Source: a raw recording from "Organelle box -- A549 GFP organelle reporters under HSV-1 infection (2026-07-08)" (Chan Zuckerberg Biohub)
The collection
Live A549 human lung adenocarcinoma cells, each well carrying one GFP-tagged organelle marker, are filmed uninfected or with mCherry-tagged herpes simplex virus 1 (HSV-1) at MOI 3. For this marker there are 32 infected fields (wells B1, C1) and 18 uninfected fields (A1, D1). Fields of one well may overlap and are not independent replicates. The movie was not chosen for what it shows and may be uneventful.
What is filmed: one infected field in four panels. Top left: GFP-SEC61B, an endoplasmic reticulum marker, as a maximum projection that may not span the cells' whole depth. Top right: label-free phase reconstructed from brightfield, one plane. Bottom left: the virus's mCherry, which fills infected cells, one plane. Bottom right: Hoechst (DNA), one plane. Spinning-disk confocal, 0.351 µm per pixel. Seven frames, at 0, 3, 6, 9, 12, 15 and 18 h after virus was added; cells can move, divide or detach unseen between frames. Fluorescence is reduced in size, shown at gamma 0.7 with fixed contrast, and the brightest parts can saturate. No correction for bleaching, drift or focus.

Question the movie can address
Do the ER reporter, cell shape, nuclear DNA stain and viral mCherry signal change over 18 h after virus addition, and if so when and in which cells?

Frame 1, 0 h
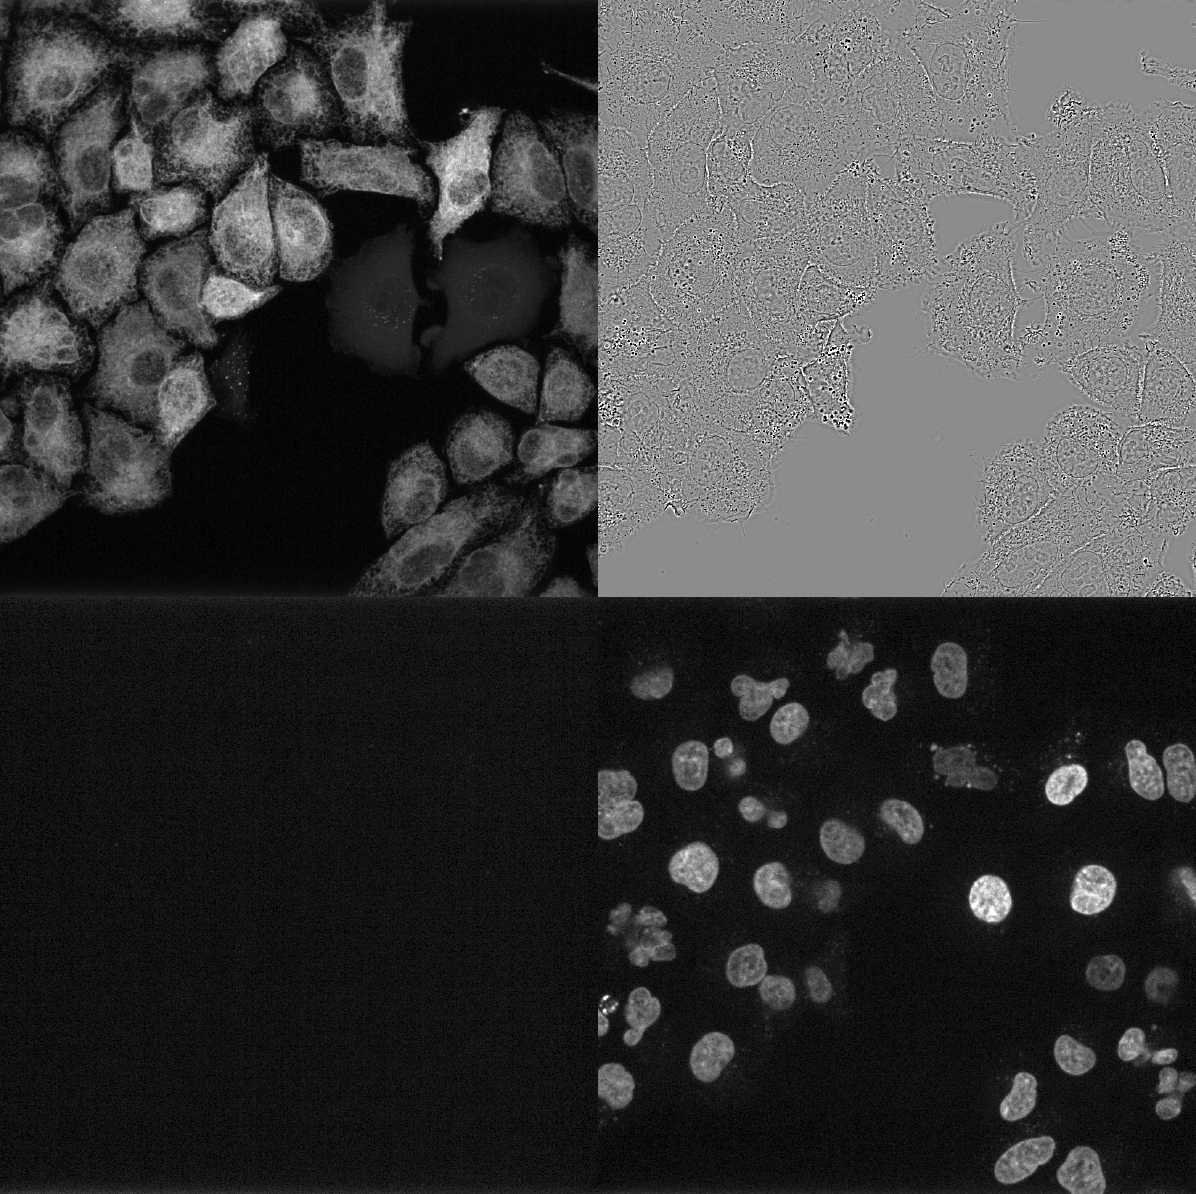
These A549 lung epithelial cells are at the start of infection, with no viral gene expression visible yet: the virus's mCherry is at background everywhere. SEC61B is a subunit of the ER's protein-translocation channel, so its GFP fusion marks the membrane network where secretory and membrane proteins are made. In most cells that network is dense around the nucleus, continues into the nuclear envelope as a faint rim, and thins to a lacy mesh at the edges. The cells lie flat in patches around open substrate, with granular cytoplasm in phase, so most are well attached.

HSV-1 delivers its genome to the nucleus, where it is transcribed and copied, and its glycoproteins are made at the ER. The movie therefore asks whether mCherry appears, and whether ER, chromatin and cell shape change with it.

The starting population is uneven. Two neighbouring spread cells carry almost no reporter yet have among the brightest, roundest nuclei; they probably lost or silenced the transgene, and their stronger Hoechst could reflect dye retention or DNA content. Several other cells already have lobed or fragmented nuclei, probably from earlier faulty divisions. That is too early to blame on the virus, so later nuclear irregularity must be judged against this baseline.

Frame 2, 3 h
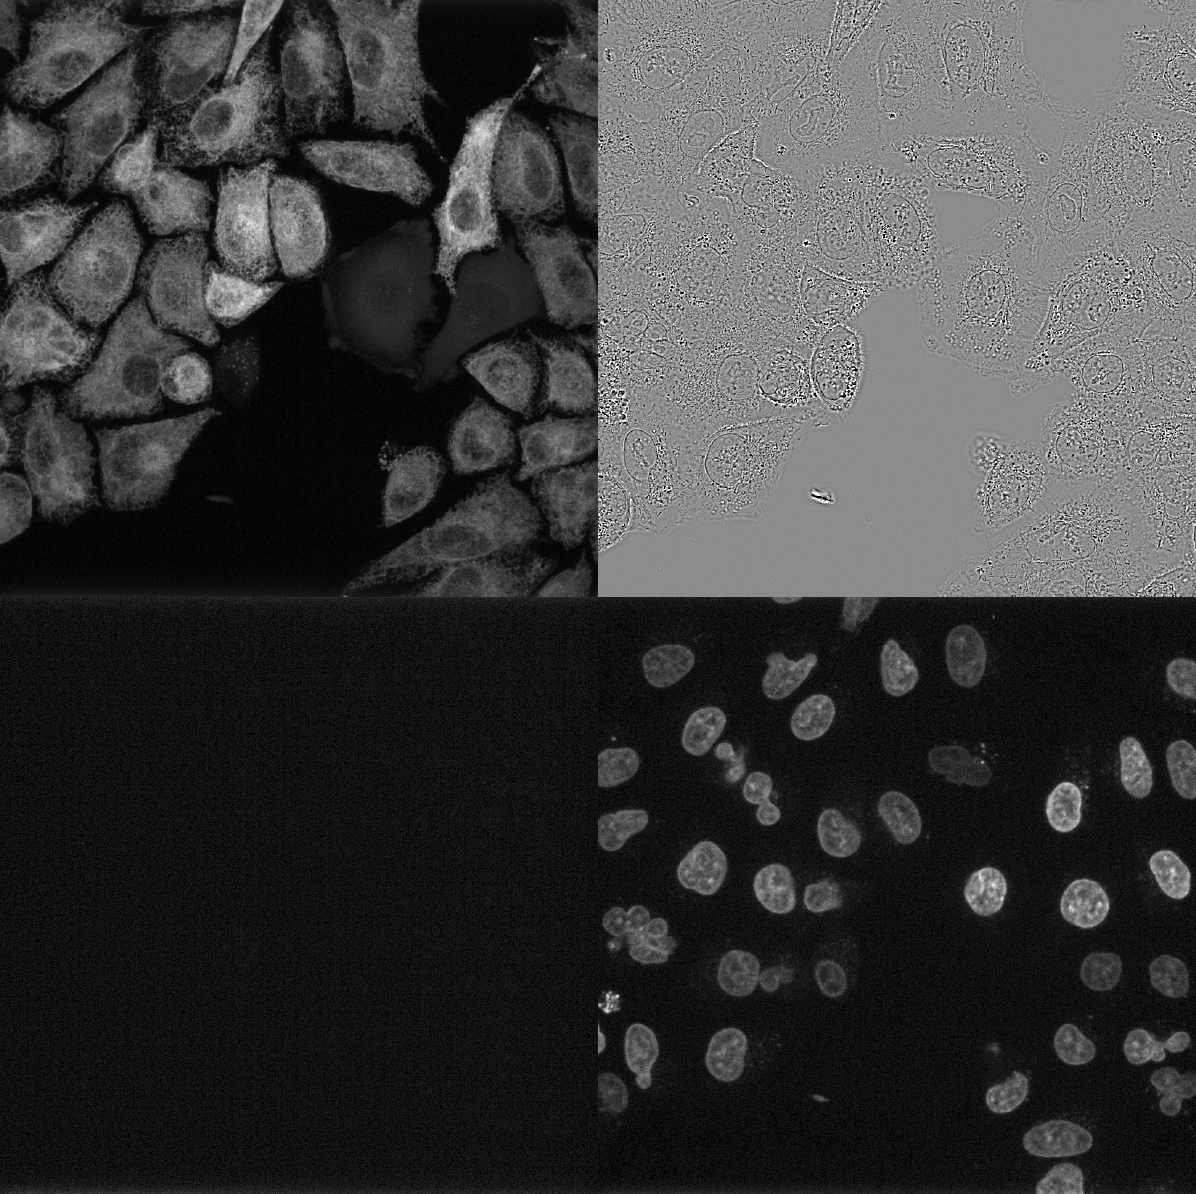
The virus still gives no detectable mCherry at 3 h. In other work HSV-1 begins immediate-early transcription within the first hours, so entry could already have happened; reporter expression and mCherry maturation take longer. SEC61B still marks a perinuclear network thinning to lacy edges, with no shared ER rearrangement.

The cells are mostly spreading and moving. The bright elongated cell stretches toward the two reporter-poor cells. Next to the open area, one small SEC61B-bright cell rounds up and its nucleus becomes small, faint and irregular, suggesting stress or early death, while its dim neighbour becomes a compact oval. Another cell bears SEC61B-positive blebs. Without mCherry, these isolated changes cannot be tied to infection.

Several nuclei are smoother, with clearer nucleoli; a focus shift may sharpen them. Some lobing was therefore reversible, perhaps from cells still settling, so my faulty-division explanation fits better for the persistent multilobed clusters. Hoechst weakens in the reporter-poor pair, possibly through dye loss or bleaching.

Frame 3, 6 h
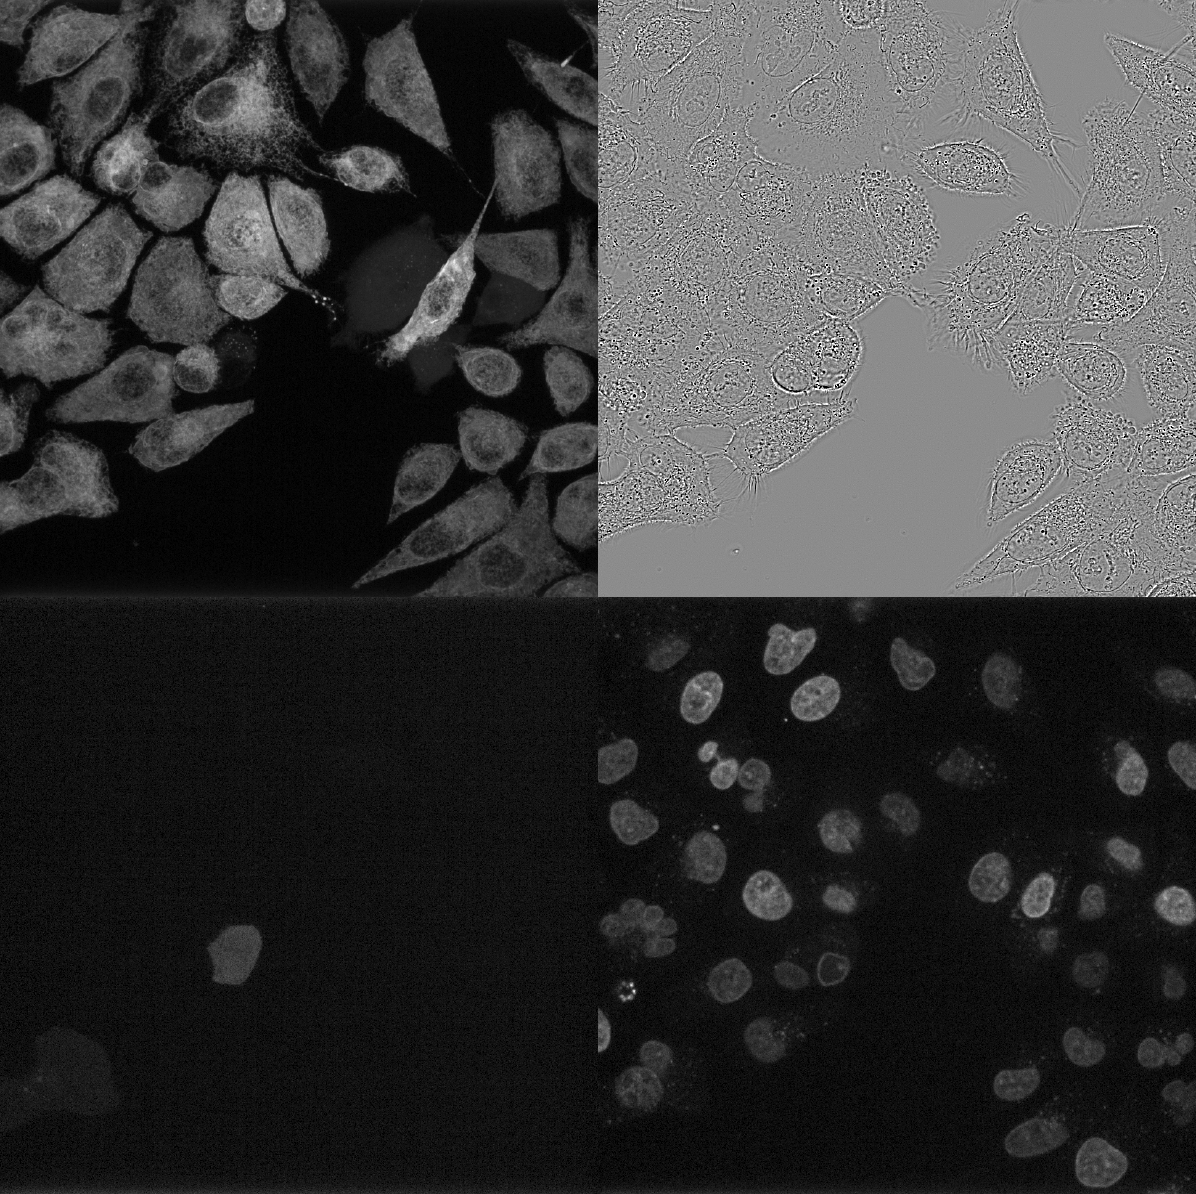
Viral gene expression has become detectable between 3 and 6 h, but in very few cells. mCherry fills the compact, SEC61B-poor cell beside the small rounded one and is much fainter in a large cell, or adjoining pair, at the lower edge of the left-hand patch. In the brighter cell, Hoechst now forms a thin rim around a dark nuclear interior. In other work, HSV-1 replication compartments expand from about 6 h and displace host chromatin to the nuclear periphery (PMC6832731), so this is probably an early sign of genome replication. Its low SEC61B preceded mCherry and cannot be called a viral effect, but its compaction at 3 h may have been.

The population as a whole starts to contract before most cells show any reporter. Borders separate and lacy edges retract, and the area covered by SEC61B-positive cells falls from about 68% to 60%, while two uninfected fields keep spreading over these hours. Hoechst also drops by about 40% in the typical nucleus, against 10% or less in those fields; nuclei lifted from the single imaging plane could explain part of it. The change is probably infection-related, although mCherry cannot yet confirm it cell by cell.

The small rounded neighbour remains intact and mCherry-negative, weakening my early-death reading, and the blebbed cell is now smooth. The SEC61B-bright elongated cell crosses the reporter-poor pair, trailing a long tail.

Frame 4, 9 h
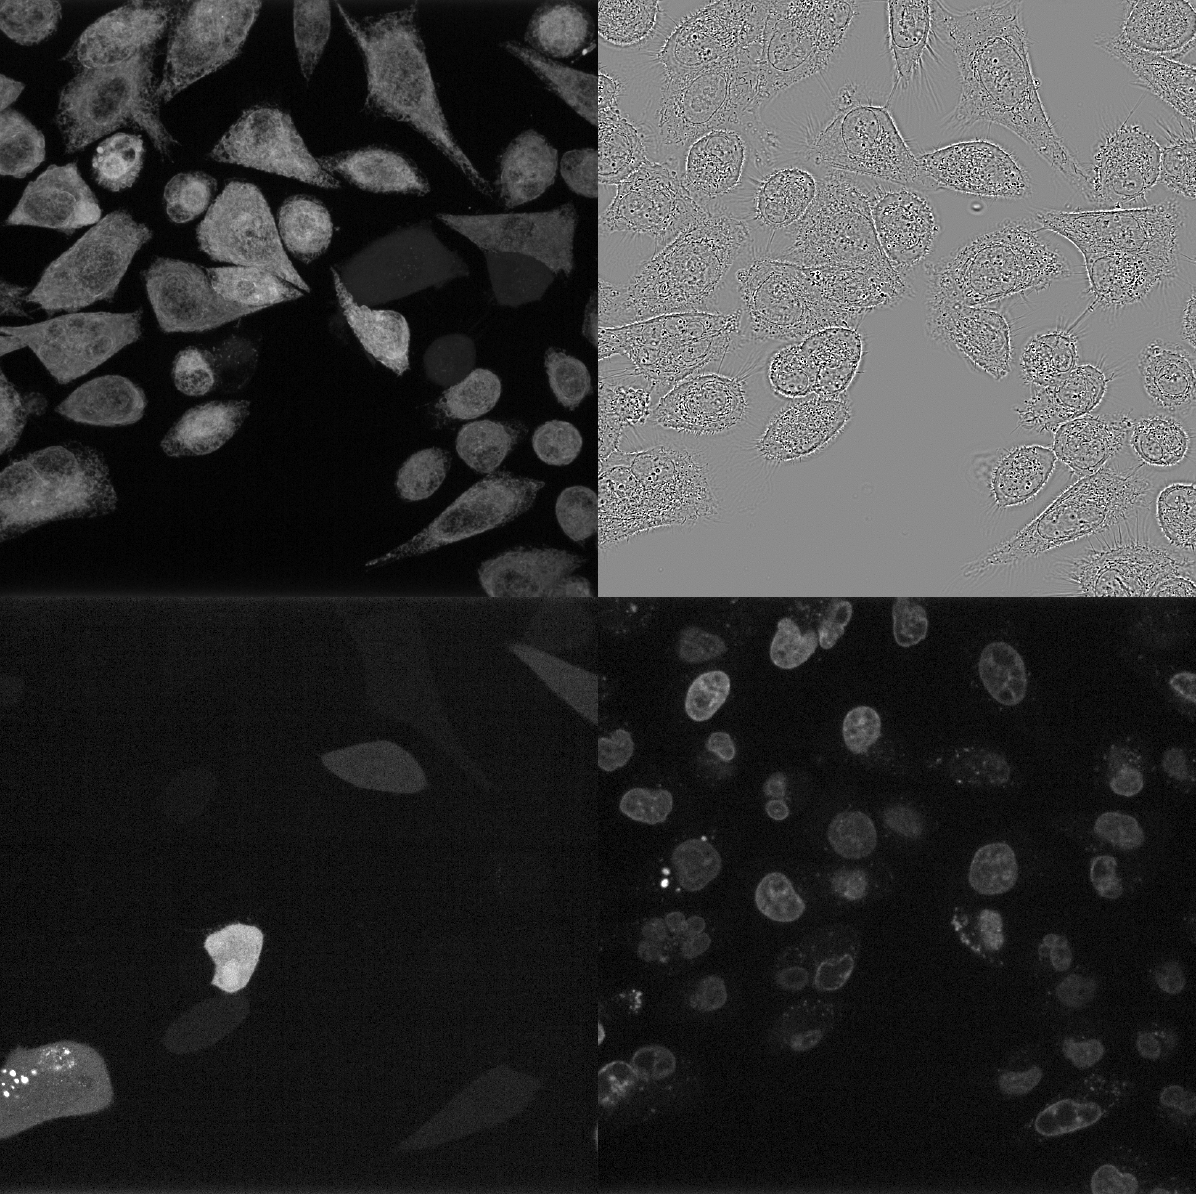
Viral gene expression is spreading through the population unevenly. The compact first cell brightens strongly, with extra mCherry over its rim-stained nucleus. The large lower cell fills too; its signal runs continuously around two nuclei, favouring one binucleate cell over a pair, and bright mCherry puncta lie over or near them, perhaps viral assemblies or aggregates. About ten other cells are newly positive, a few barely above background, probably because entry or expression began later; in other work at similar dose, onset differs between cells by more than 3 h (PMC5671993).

Dark, Hoechst-poor areas now open inside several nuclei: the lower spindle, both nuclei of the binucleate cell, the long upper cell, where they are still separate pockets, and one reporter-poor cell whose mCherry is only just appearing. This supports replication compartments displacing chromatin, even where reporter is weak. Other positive cells show no clear rim.

Contraction becomes widespread. SEC61B-positive cells now cover about 47% of the field, down from 60%, and the SEC61B-bright migrating cell withdraws its long tail. Most rounded cells lack visible mCherry, yet two uninfected fields go on spreading, so infection probably drives the rounding before reporter is detectable. Some positive cells stay spindle-shaped, so rounding is not required for expression.

SEC61B still forms a mesh in positive cells. One mCherry-negative cell rounds up with small SEC61B-bright beads at its surface; its dark interior areas are lobes of its nucleus, outlined by SEC61B.

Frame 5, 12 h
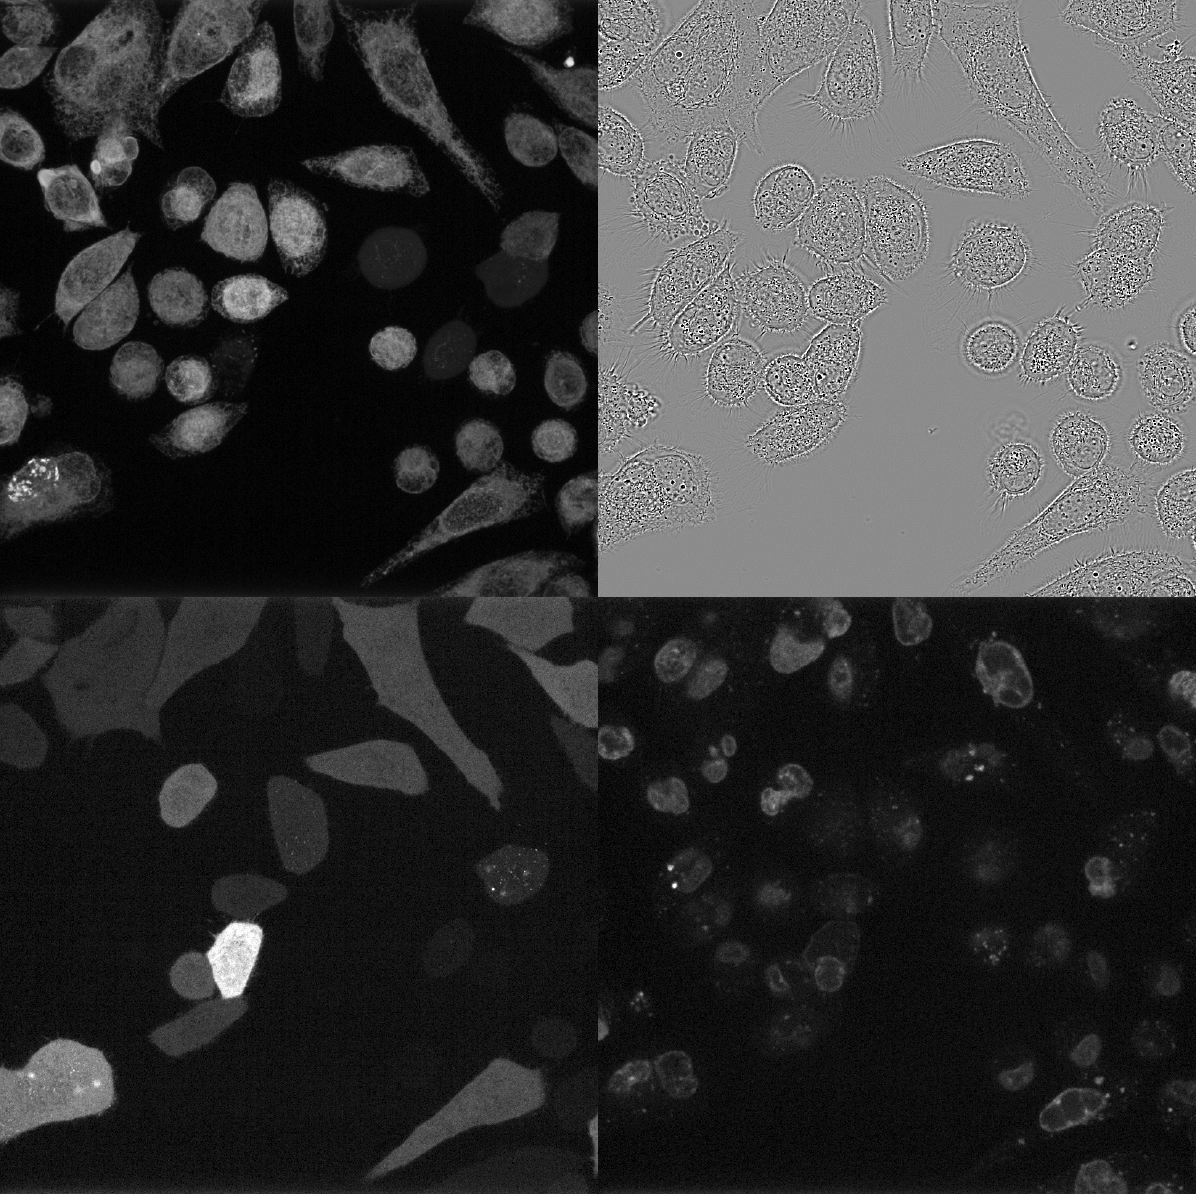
Viral gene expression has now reached a large part of the population, with roughly twice as many mCherry-positive cells as at 9 h, including most of the spread cells along the upper edge. The first cell brightens further, and its small rounded neighbour is newly positive. That neighbour rounded at 3 h, so rounding can precede detectable reporter by hours. One of the reporter-poor pair is now clearly positive and carries mCherry puncta, so weak SEC61B labelling does not mark resistant cells. Many contracted cells, including the former migrating cell, are round without detectable mCherry, while the long upper cell and lower spindle are positive and still extended. Cell shape alone therefore does not report how far viral expression has gone.

In those two extended cells, Hoechst outlines enlarged dark nuclear areas, strengthening the case for growing replication compartments.

The clearest ER change is in the large binucleate cell: SEC61B gathers into dense patches over one nucleus, where mCherry puncta lay at 9 h and are now fewer in the imaged plane. In other work HSV-1 condenses the ER around the nuclear rim (PMC9262197), so late infection probably collapses or stacks ER and nuclear-envelope membrane there, but other positive cells keep meshlike ER. In the small mCherry-negative cell with a divided nucleus, SEC61B lines nuclear lobes that contain Hoechst, so its blister-like outlines are nuclear envelope rather than a sign of death.

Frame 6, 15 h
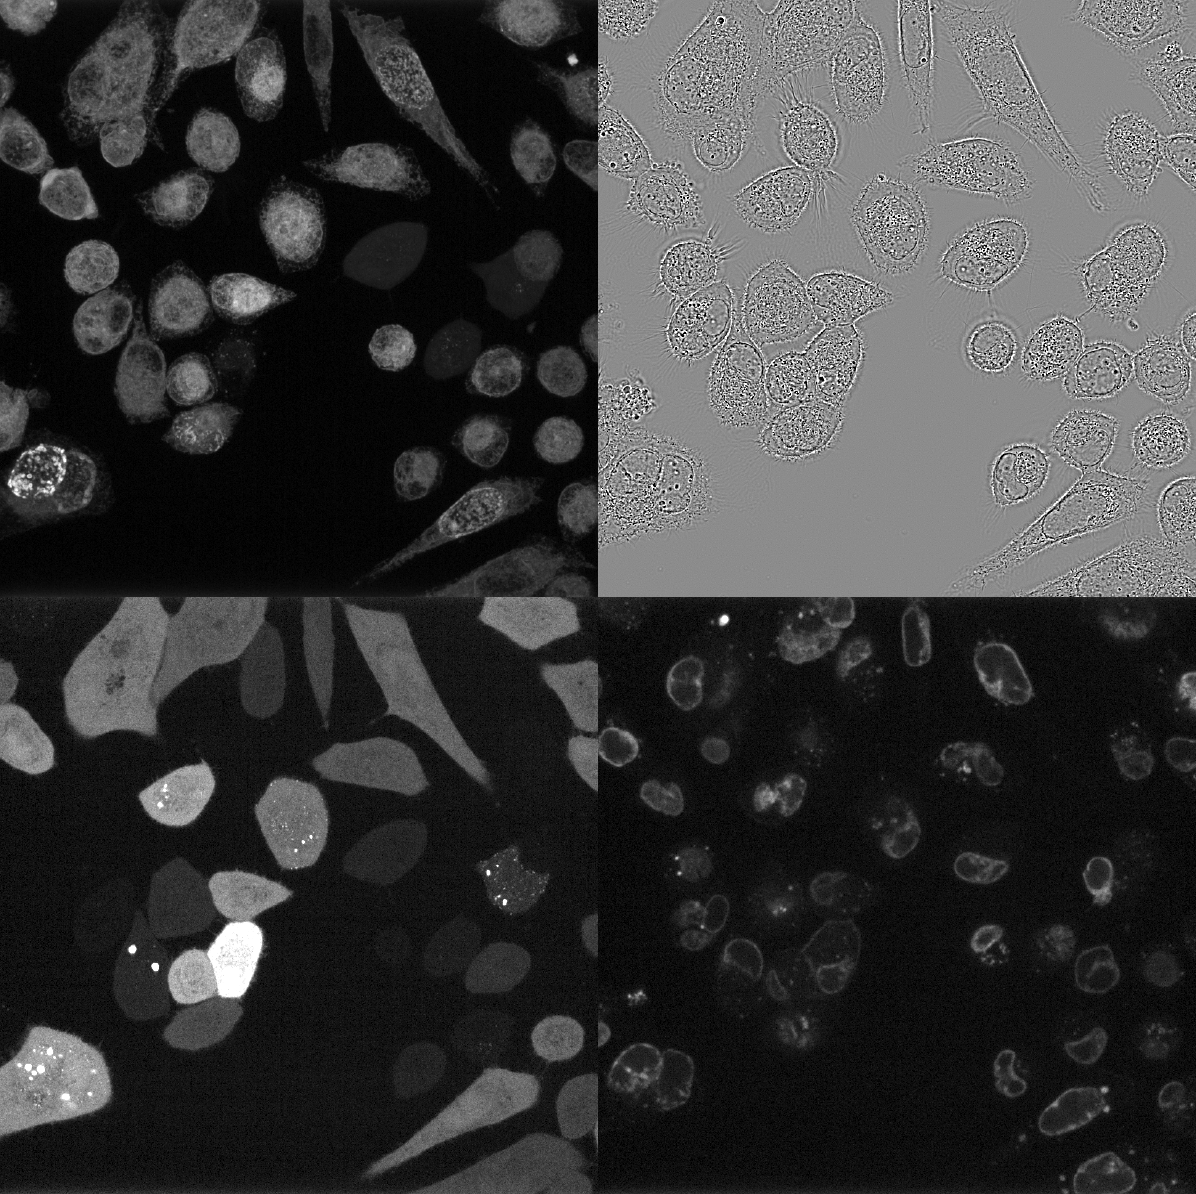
Infection is now in its late phase in the earliest cells and reaches most of the population. mCherry climbs in nearly all positive cells and appears weakly in many rounded cells on the right, including the former migrating cell, and in the second of the reporter-poor pair. Many cells that were rounded but negative at 12 h were therefore probably infected already. Yet one round cell elongates as it turns positive, with two large mCherry puncta, so rounding is reversible.

Hoechst now outlines dark-centred nuclei in many cells, consistent with spreading replication compartments. Sharper focus may help, but rims are much commoner than in two uninfected fields at the same time.

The ER change is no longer confined to one cell. SEC61B patches envelop one nucleus of the binucleate cell and begin around the other. The weakly mCherry-positive cell just below the first one gains coarse patches without any mCherry puncta, and the long upper cell and lower spindle gain mottled SEC61B over their nuclei. Infected cells in a second well develop similar patches, whereas two uninfected fields keep meshlike ER, so infection is the likely cause. The location suggests remodelled nuclear envelope or adjoining ER. Large mCherry puncta are again numerous in the binucleate cell; with one plane imaged, their dip at 12 h may have been a matter of focus.

